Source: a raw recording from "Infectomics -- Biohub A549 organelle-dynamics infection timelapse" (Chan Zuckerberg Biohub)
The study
Live A549 human lung adenocarcinoma cells carrying fluorescent reporters were filmed over time on a combined label-free and light-sheet microscope. With this marker the archive holds 30 fields given Zika virus (MOI 5) and 6 uninfected fields. The collection documents organelle dynamics during infection; nobody chose this field for what it shows, and it may be uneventful.

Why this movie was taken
It is one Zika field, MOI 5, well B4. Left panel: fluorescence, green = TOMM20 (mitochondria), magenta = pAL17 (viral infection reporter). The record does not explain how pAL17 works; from general knowledge, flavivirus sensors of this kind are anchored in the endoplasmic reticulum and move into the nucleus once the viral protease cuts them. Right panel: label-free phase of the same field, one plane. 61 frames, 30 min apart, 5 to 35 h after infection (taking the archive's 'hours post perturbation' as the first frame); virus was added before filming. 0.227 µm per pixel. Fluorescence is a projection that may miss part of the cells' depth, shown with gamma 0.7 and fixed contrast; the brightest parts can saturate. Bleaching, drift and focus are uncorrected.

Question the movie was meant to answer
Do the reporter's location and brightness, the mitochondria and the cells' appearance change over these 30 h, and if so when and in which cells?

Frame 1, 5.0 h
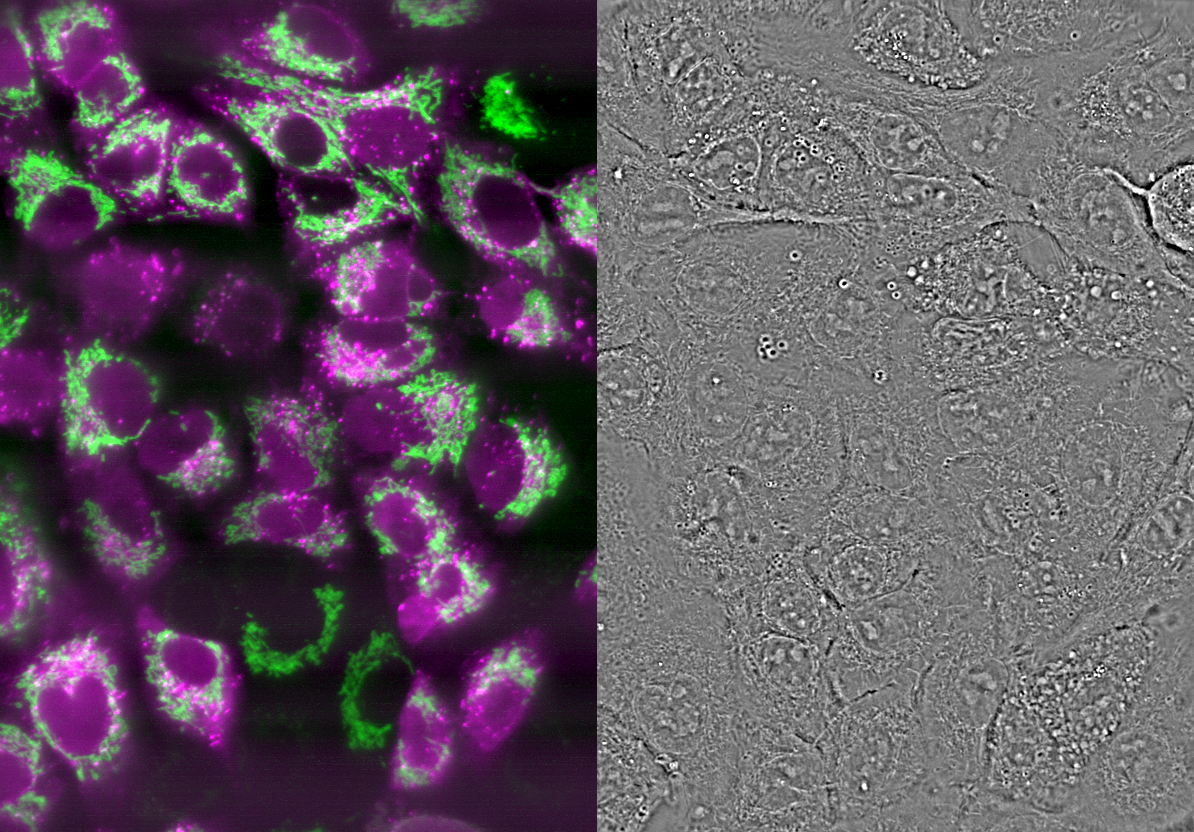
These A549 cells form a nearly continuous epithelial layer carrying two reporters. TOMM20, part of the outer-membrane import receptor, marks the mitochondria; pAL17 is meant to register infection. In other work, Zika RNA is translated at the ER, and the viral NS2B-NS3 protease cuts the polyprotein there while replication compartments form in the ER membrane. If pAL17 is an ER-tethered sensor, cutting should release it into the nucleus, so the movie tests when each cell builds up protease and what happens to its mitochondria.

At 5 h most cells look healthy: they are spread, with smooth nuclei and clear nucleoli in phase, and their mitochondria form tubular networks around or to one side of the nucleus. A few cells are already packed with refractile granules or vacuoles, and one at the right edge is rounded, either dividing or detaching.

pAL17 varies widely. Two neighbouring upper cells exclude it from their nuclei, as expected of uncut sensor, while many others have a diffuse nuclear haze. That could be early cleavage, leaky baseline or out-of-focus cytoplasm in the projection, so it is not yet proof of infection. Perinuclear puncta are probably reporter aggregates or lysosomes. Two lower cells show TOMM20 but almost no pAL17, so they cannot report infection.

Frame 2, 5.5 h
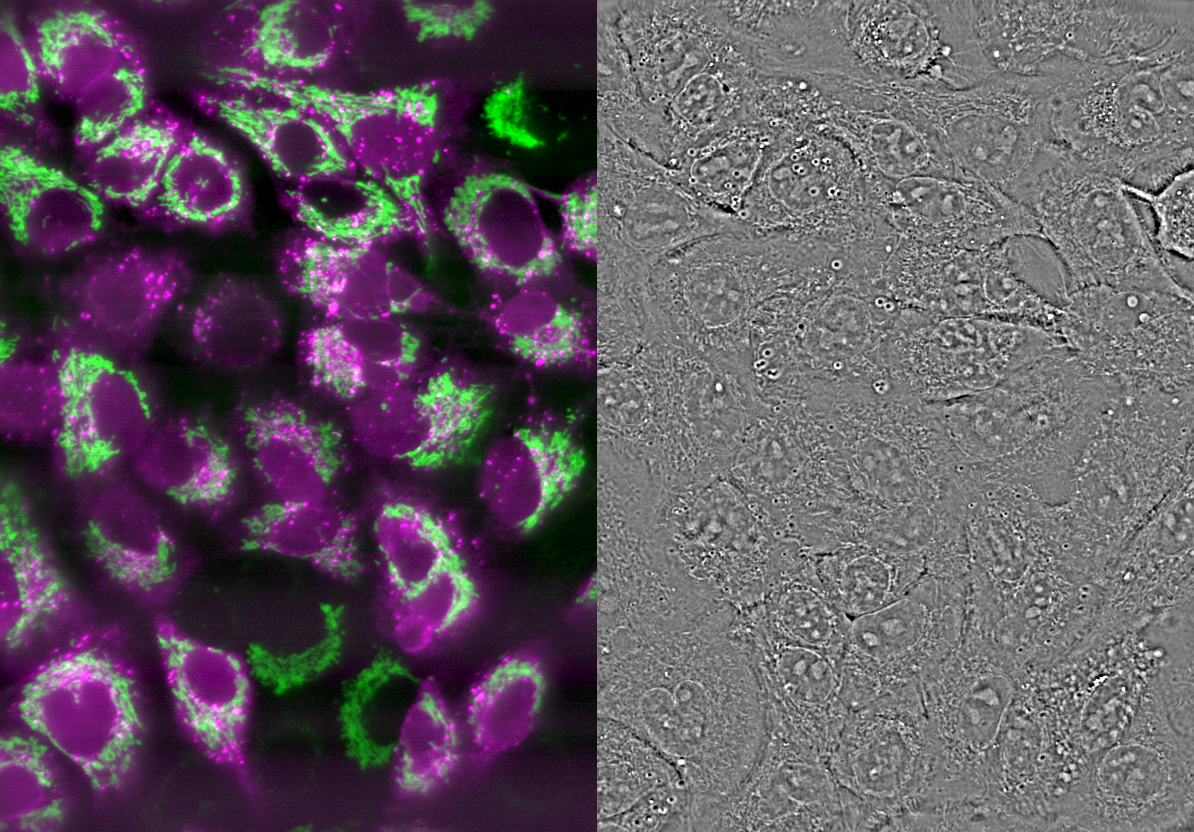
The infection readout has not clearly moved in this half hour. Nuclear pAL17 haze stays similar in most cells, and the lower of the two upper cells with dark nuclei still excludes the reporter, so there is no evidence of a new burst of protease cleavage. The hazy nuclei look like a standing baseline so far, although slow early cleavage remains possible.

The cells are busy with ordinary motility and organelle transport. In the central cluster, one cell's mitochondria, earlier curved beneath its nucleus, now gather into a large mass on one side and a small group on the other, and the two lower central cells press closer together. The networks remain tubular, with no general fragmentation; microtubule motors and shape change probably move them. pAL17 puncta shift too, but stay concentrated near the mitochondria-rich cytoplasm.

The rounded cell at the right edge remains tethered by a thin process and has not visibly divided or detached. Granules look sparser in some cells, but a focus change could explain that.

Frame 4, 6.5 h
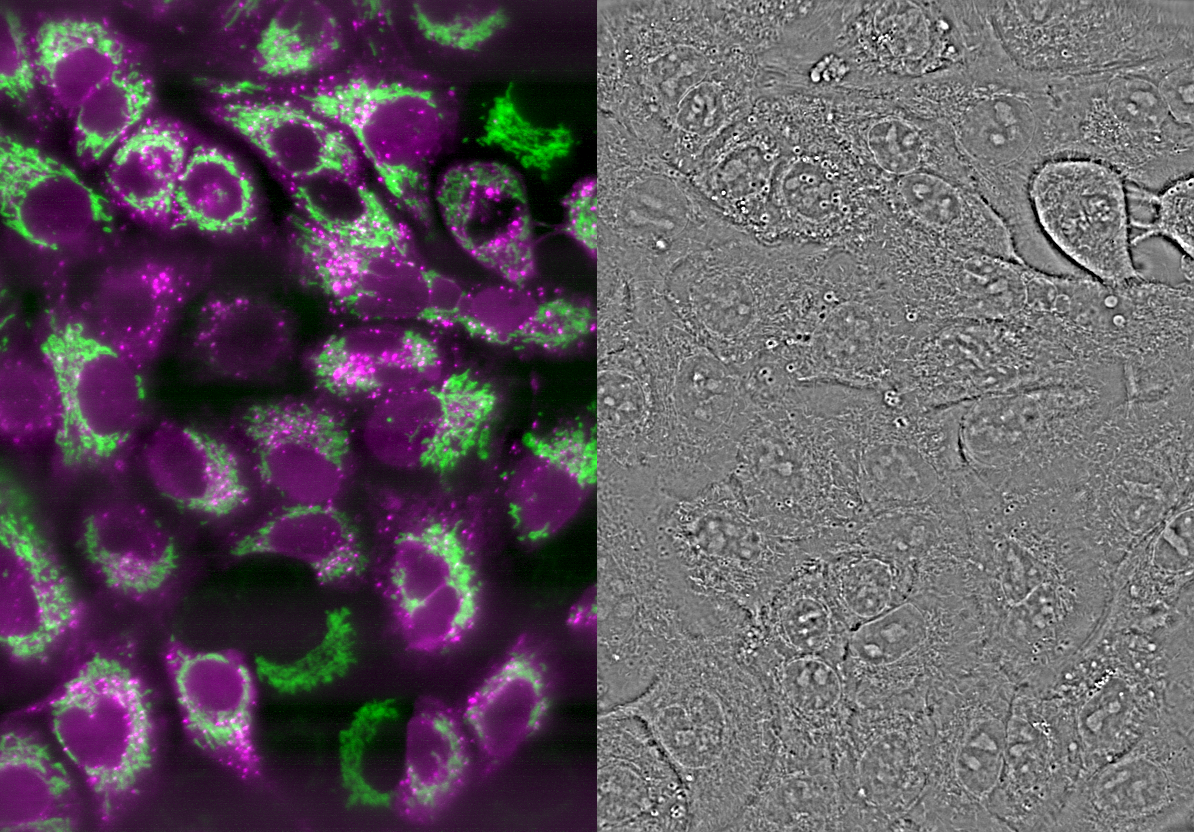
A spread cell beside the rounded one at the right edge enters mitosis between 6.0 and 6.5 h. At 6.0 h it still has an oval nucleus and dense perinuclear mitochondria, but the nucleus looks grainy in phase and its nucleoli are no longer distinct, as expected while chromatin condenses. By 6.5 h it has contracted into a thick teardrop, tethered by thin strands to its neighbour, with short rods at its center in phase that are probably condensed chromosomes. Its mitochondria now look shorter and spread through the cell body, around an irregular central zone that largely excludes diffuse pAL17.

Envelope breakdown would explain the lost nuclear haze, since it lets soluble nuclear protein mix with cytoplasm while chromosomes exclude it. The chromosomes are not yet lined up in a tidy plate, so this is probably prometaphase. Losing nuclear haze this way is opposite to the expected cleavage signal.

Elsewhere infection remains unproven: the upper pair still has nuclei darker than their surroundings, and other nuclei keep their haze without a clear rise. Most mitochondrial networks stay tubular and keep being rearranged, including one drawn out toward the central cluster.

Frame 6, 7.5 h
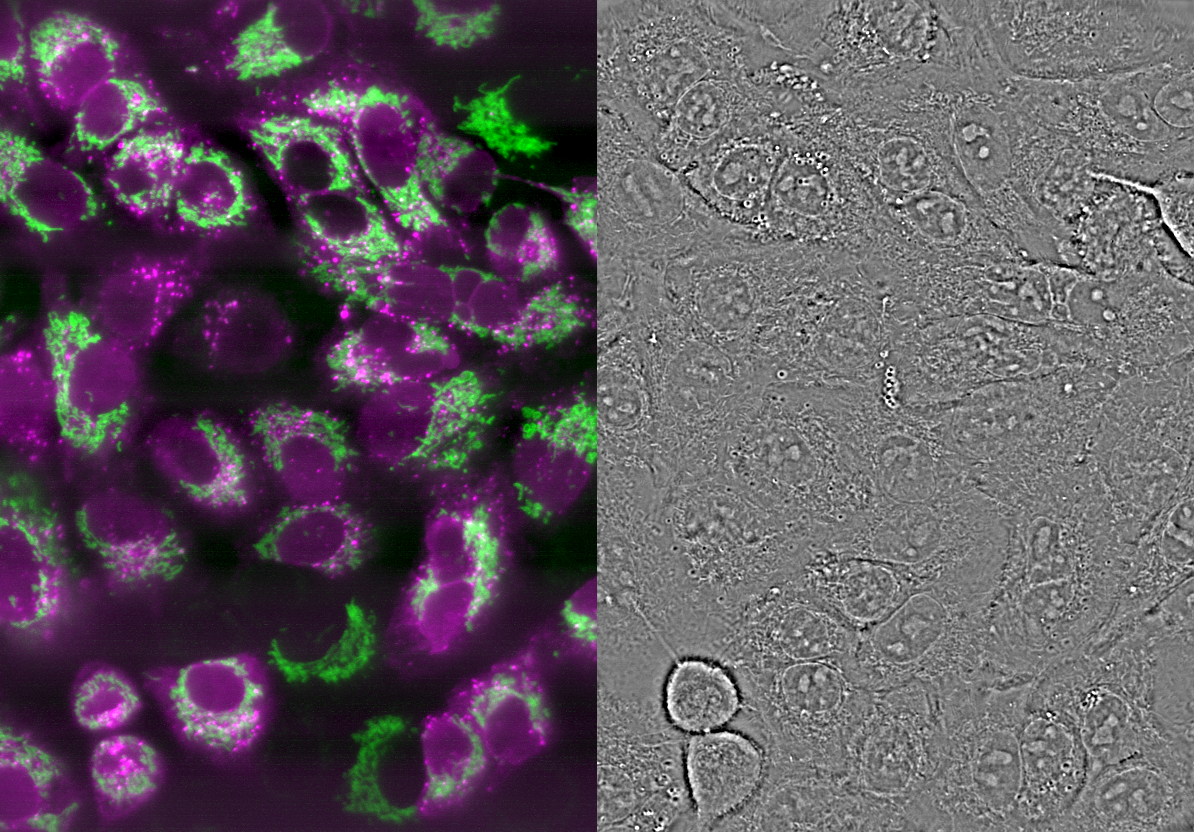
Two cells complete division. The teardrop cell beside the right edge has become two small cells by 7.0 h, and by 7.5 h both have flattened, with mitochondria gathering beside re-formed nuclei. A second cell, near the lower left, follows the same schedule half an hour later: still spread at 6.5 h, it is contracted at 7.0 h, with mitochondria scattered around a dark center where phase shows condensed chromosomes, and is two round daughters at 7.5 h. Each goes from a spread cell to two daughters in about an hour. Dispersing the network probably helps both daughters inherit mitochondria.

The dark center in place of nuclear haze therefore marks chromosomes excluding pAL17 after envelope breakdown. Diffuse signal returns to the daughters' nuclear regions, suggesting that much of the haze is a real, soluble nuclear pool re-imported after mitosis. That does not show whether viral protease released it.

The upper pair still has dark nuclei, and other cells show no clear nuclear rise or mitochondrial fragmentation. Whatever their infection status, these two cells could still divide.

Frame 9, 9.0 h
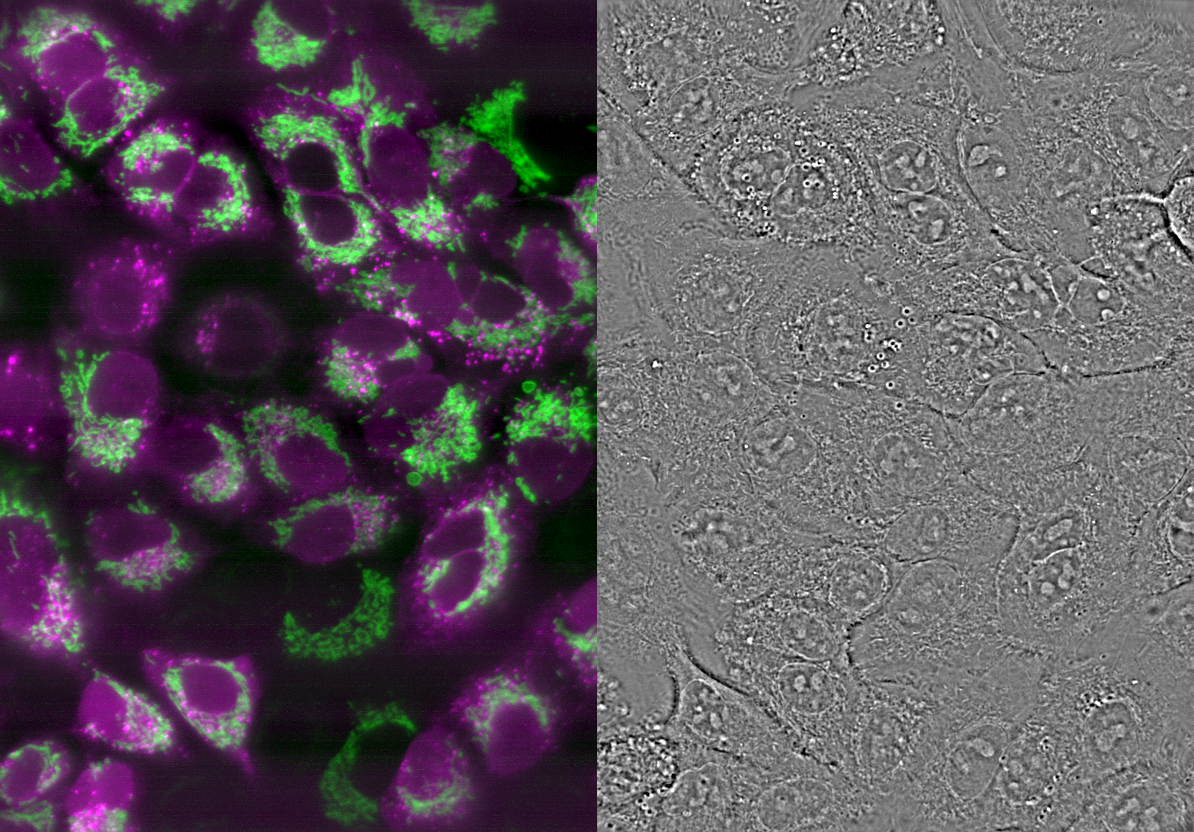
The newly divided cells finish returning to interphase, with no sign yet of a viral block. The lower-left daughters, round at 7.5 h, are already spreading by 8.0 h. By 9.0 h the upper one is elongated, its mitochondria packed on one side of a nucleus filled with diffuse pAL17. This strengthens the case for a re-imported soluble pool, although its brightness may partly reflect a still-thick cell and does not reveal viral cleavage.

In the TOMM20-bright cells right of center, some mitochondria now form distinct rings about 3 µm across, seen at the network edge from 8.0 h and clearest at 9.0 h. These could be tubules closed into loops or swollen spheres outlined by their outer membranes. Oxidative or membrane-potential stress can cause either, but high TOMM20 expression or light exposure is as plausible as infection.

Most other networks remain tubular. The upper pair still excludes pAL17 from its nuclei, so no cell shows a convincing sensor switch.

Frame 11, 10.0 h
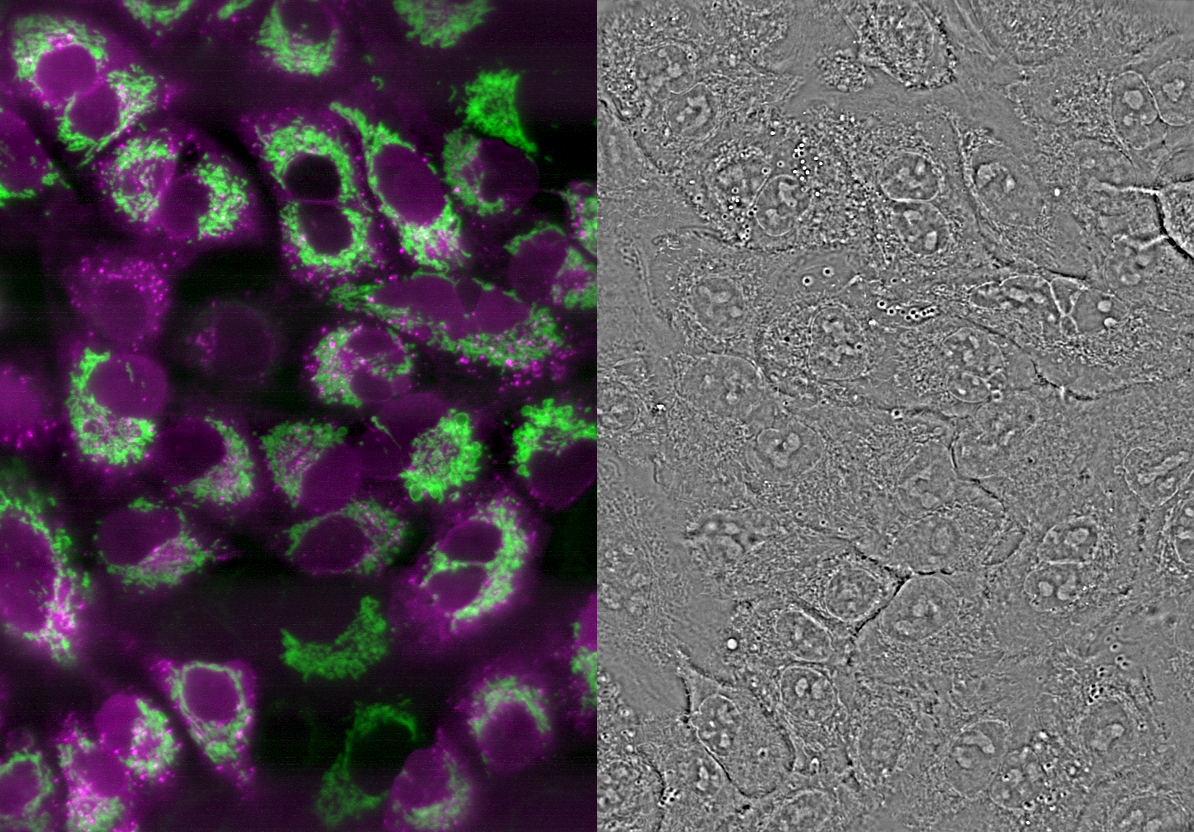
The infection readout still has not switched by 10 h. The upper pair keep the darkest nuclei, and a thin pAL17 line persists where the two nuclei meet, which would suit a sensor held in ER or envelope membrane, or simply a cell border. Other nuclei keep their haze without a convincing rise.

Mitochondrial positioning changes faster. In the cell just right of that pair, a cluster above the nucleus at 9.0 h is drawn down by 10.0 h into a strand hugging a now clearly oval nucleus. In the central cell, the separate groups join into an arc partly overlying the nucleus. Microtubule transport and cell reshaping probably drive both, with networks staying mostly tubular.

Rings persist at the edge of the TOMM20-bright cell right of center, now several along a more compact mass. The isolated ring in its neighbour is no longer distinct at 9.5 h, so individual rings may be short-lived. Their restriction to very bright cells still fits an overexpression effect at least as well as infection.

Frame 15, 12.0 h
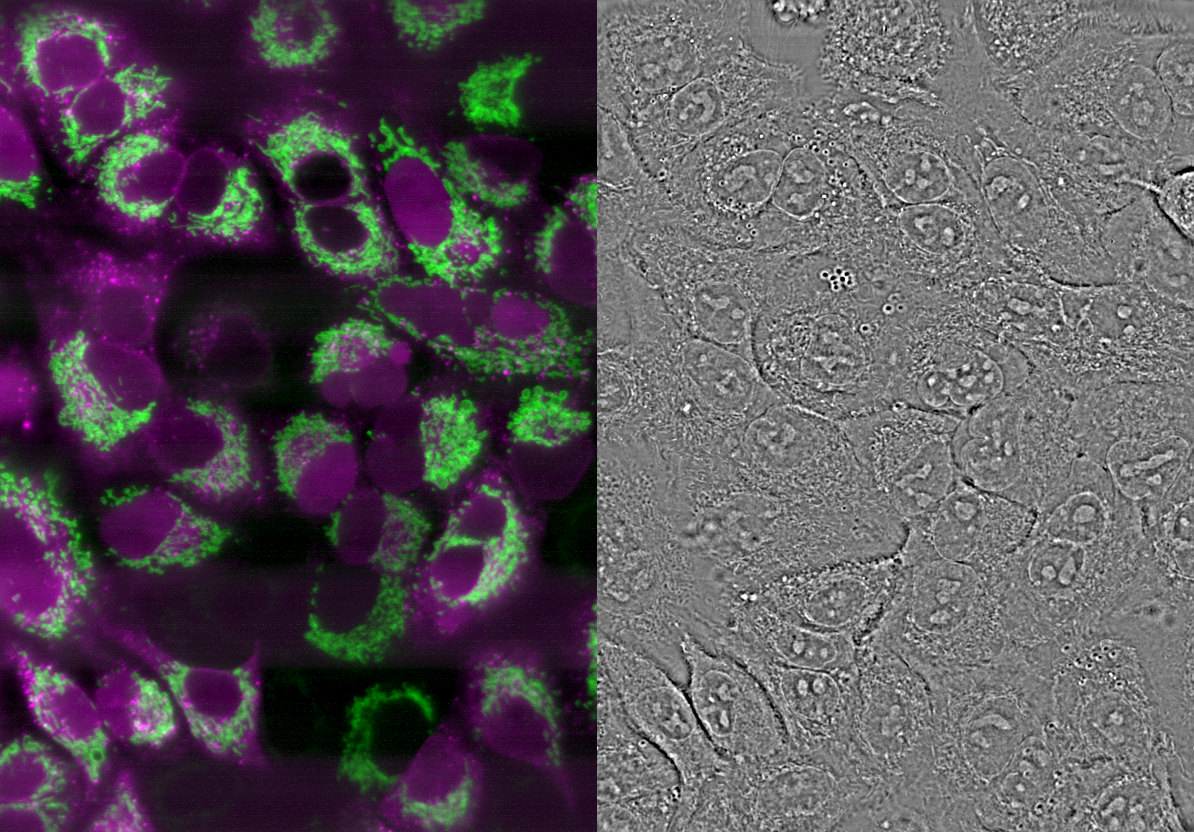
The first candidate sensor responses appear, in a few cells only. The cell just right of the upper pair and one below the center both gain nuclear pAL17, gradually from about 10.5 to 12.0 h, until each nucleus stands out as a smooth oval. The smaller of two nuclear profiles in an elongated cell right of center also brightens, to a similar level, while its larger partner does not. Several neighboring nuclei do not brighten comparably. That favors a local change, as expected if viral protease releases the reporter for nuclear import, but nuclear thickening or focus could contribute. Continued accumulation would strengthen the case; the upper pair still has dark nuclei.

The mitochondria stay networked but keep moving. In the central cell they withdraw from over the nucleus by 10.5 h, exposing a lobed nuclear pAL17 area and a small round body beside it, perhaps a bleb or micronucleus. In the large left-edge cell they spread and look shorter, with loop-like profiles, so rings may not be confined to the brightest cells.

Cytoplasmic pAL17 puncta also thin out in several cells, possibly through clearance or bleaching.

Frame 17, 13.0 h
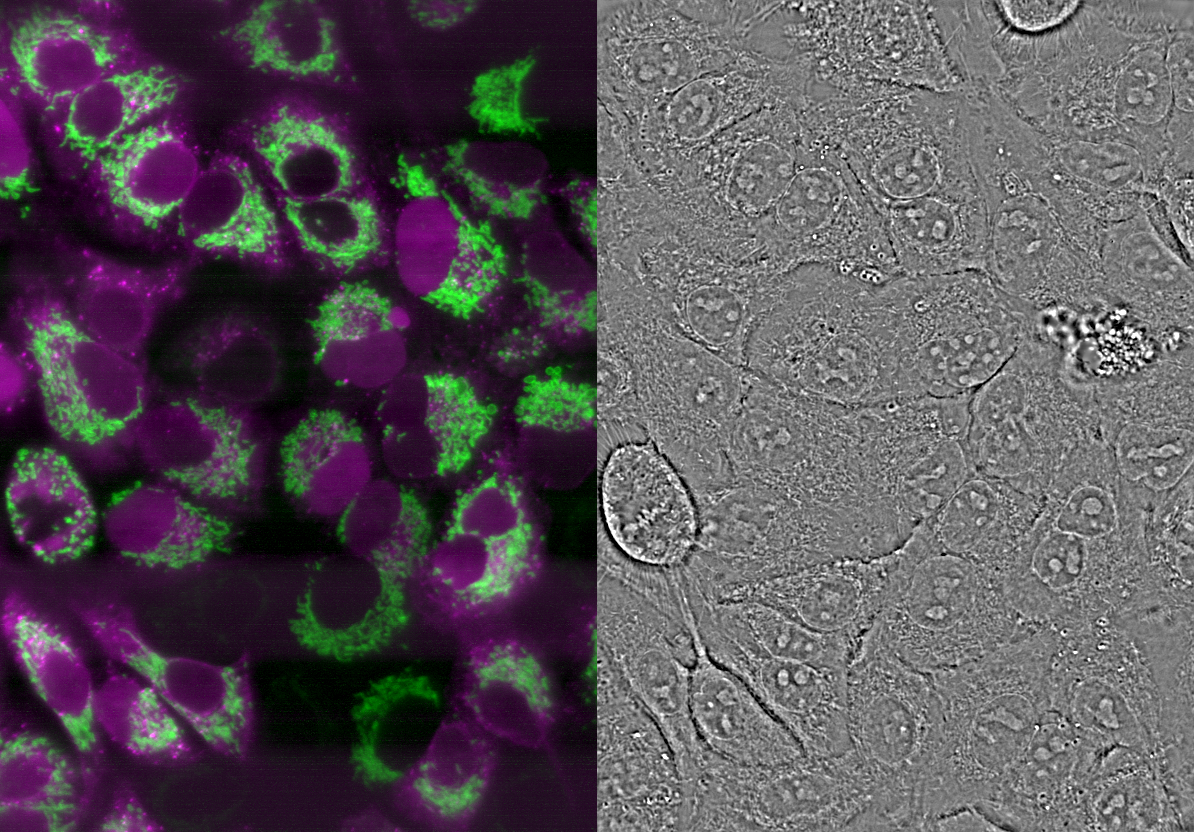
One cell enters mitosis while another dies. The large left-edge cell loses its distinct pAL17 nucleus by 12.5 h as its mitochondria scatter, then by 13.0 h rounds up on retraction fibers, with short mitochondria around a dark, irregular center. That suits envelope breakdown followed by chromosomes excluding pAL17. Its shortened mitochondria at 12.0 h therefore probably reflected preparation for division, when CDK1 is known to promote Drp1-driven fission, rather than stress.

Right of center, the elongated cell with two nuclear profiles collapses between 12.0 and 12.5 h into a blebbed, refractile mass, leaving faint mitochondrial fragments; by 13.0 h the mass is more compact. The blebbing suggests apoptosis. The smaller profile had brightened to about the level of the candidate responders just before, so this may be the first candidate to die, although the larger one stayed dim and the cause is not visible.

The two earlier candidates keep bright nuclei, and the cell left of the upper pair may be joining them. The upper pair still excludes pAL17. In the central cell, the pAL17-filled body now sits apart from the nucleus, favoring a micronucleus.

